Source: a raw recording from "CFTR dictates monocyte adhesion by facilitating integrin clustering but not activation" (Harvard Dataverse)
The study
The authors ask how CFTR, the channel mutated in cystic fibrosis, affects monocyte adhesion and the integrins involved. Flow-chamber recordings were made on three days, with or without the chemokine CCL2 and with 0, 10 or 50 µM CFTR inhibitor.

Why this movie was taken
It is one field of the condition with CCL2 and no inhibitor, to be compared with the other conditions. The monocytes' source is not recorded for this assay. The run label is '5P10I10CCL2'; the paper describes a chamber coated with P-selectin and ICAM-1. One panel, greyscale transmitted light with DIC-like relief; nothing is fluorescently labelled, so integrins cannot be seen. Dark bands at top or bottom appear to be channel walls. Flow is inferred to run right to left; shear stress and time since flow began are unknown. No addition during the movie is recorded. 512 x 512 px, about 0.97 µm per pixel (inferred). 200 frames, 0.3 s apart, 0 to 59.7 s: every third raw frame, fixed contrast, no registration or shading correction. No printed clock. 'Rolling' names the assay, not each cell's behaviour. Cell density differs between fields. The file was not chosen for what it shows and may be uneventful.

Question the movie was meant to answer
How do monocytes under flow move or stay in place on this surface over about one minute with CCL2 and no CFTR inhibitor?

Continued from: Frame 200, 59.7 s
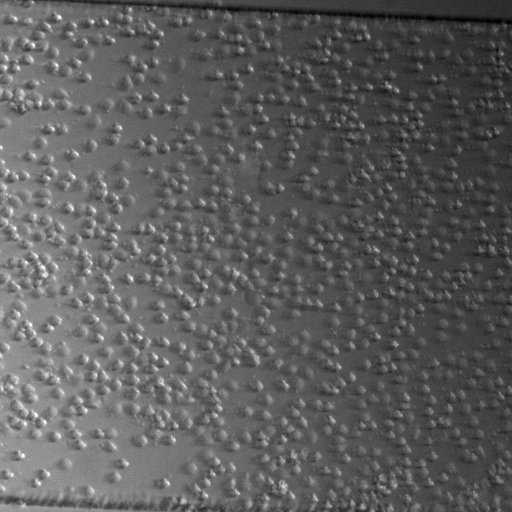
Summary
The monocytes lie on a mimic of inflamed endothelium. P-selectin should let them roll on short-lived PSGL-1 bonds, and CCL2 signalling should activate β2 integrins to grip ICAM-1; neither step is labelled here. From 0 to 59.7 s the population stays divided. About 90% of roughly 820 cells hold position over any few seconds, and well over 80% of the starting positions still carry a matching cell at the end. A minority creep downstream at about 1 to 5 µm/s with uneven pace, as expected of rolling on few bonds. From the first seconds, small aggregates travel faster, roughly 15 to 50 µm/s with bursts of 90 µm/s or more, probably because they protrude into faster flow. Motion is two to three times commoner near the lower wall and falls from about 9% to 5% of cells per 2 s after about 40 s.

Aggregates often slow beside holders, some briefly (14.4 to 16.5 s), others for seconds (25.8 to 32.1 s), and they shed, gain or rearrange members. Recent captures can fail abruptly: one cluster breaks away at about 300 µm/s (16.2 to 16.5 s) and a rosette folds within 0.3 s (by 34.2 s). Cells that have held for 10 s or more are seldom lost, about one to three of over 700 in 2 to 4 s.

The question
Partly answered. With CCL2 and no CFTR inhibitor, most monocytes stay in place for the minute, some creep as in rolling, and aggregates move intermittently between catching sites. Comparing 0.0, 17.4, 34.2 and 59.7 s shows persistent holders; 2.1 to 9.9 s shows creep; 3.3 to 21.0 s shows fast aggregates and braking.

Distances rest on an inferred scale. Shear is unknown, rotation is unresolved, and crowding and cell overlap blur identities. Crowding alone is an unlikely reason for holding: another CCL2 field of that day, about half as crowded, also kept about 90% in place over 10 s. Two fields without CCL2 kept about 60% and 20%, and one with CCL2 and 50 µM inhibitor about 30 to 40%. That agrees with CCL2 and uninhibited CFTR favouring arrest, but these are few fields of differing density, so they are no test. Holding fits integrin-supported arrest, yet selectin bonds or cell contacts could contribute, and P-selectin itself can extend β2 integrins on neutrophils under flow [PMC9692129].

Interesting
1. Holders seem to brake passing aggregates (14.4 to 32.1 s), and one cluster crosses a crowded patch in stops and runs averaging about 20 µm/s (45.9 to 49.2 s). This could be secondary capture through L-selectin and PSGL-1. Braking: fairly sure; mechanism: unsure. Test with L-selectin or PSGL-1 blockade, and sparse loading or inert beads to assess crowding.

2. Neighbouring cells behave differently under similar flow: at 7.2 s two of three creep, and at 33.6 to 33.9 s one of a pair releases. This could reflect cell-to-cell variation in CCR2, integrin activation, bond number or time since landing. Difference: confident; cause: unsure. Test by tracking cells with conformation-sensitive β2 antibodies and CCR2 staining, and by checking coating uniformity.

3. Sharply seen holders stay round for the minute, so adhesion appears separate from spreading. However, most blurred, low-relief cells hold while most movers are sharp; the blurred ones may lie closer to the floor, and some could be flattened. Moderately sure for the sharp cells, unsure for the blurred. Test with longer recordings, interference reflection microscopy, β2 blockade and stepped shear.

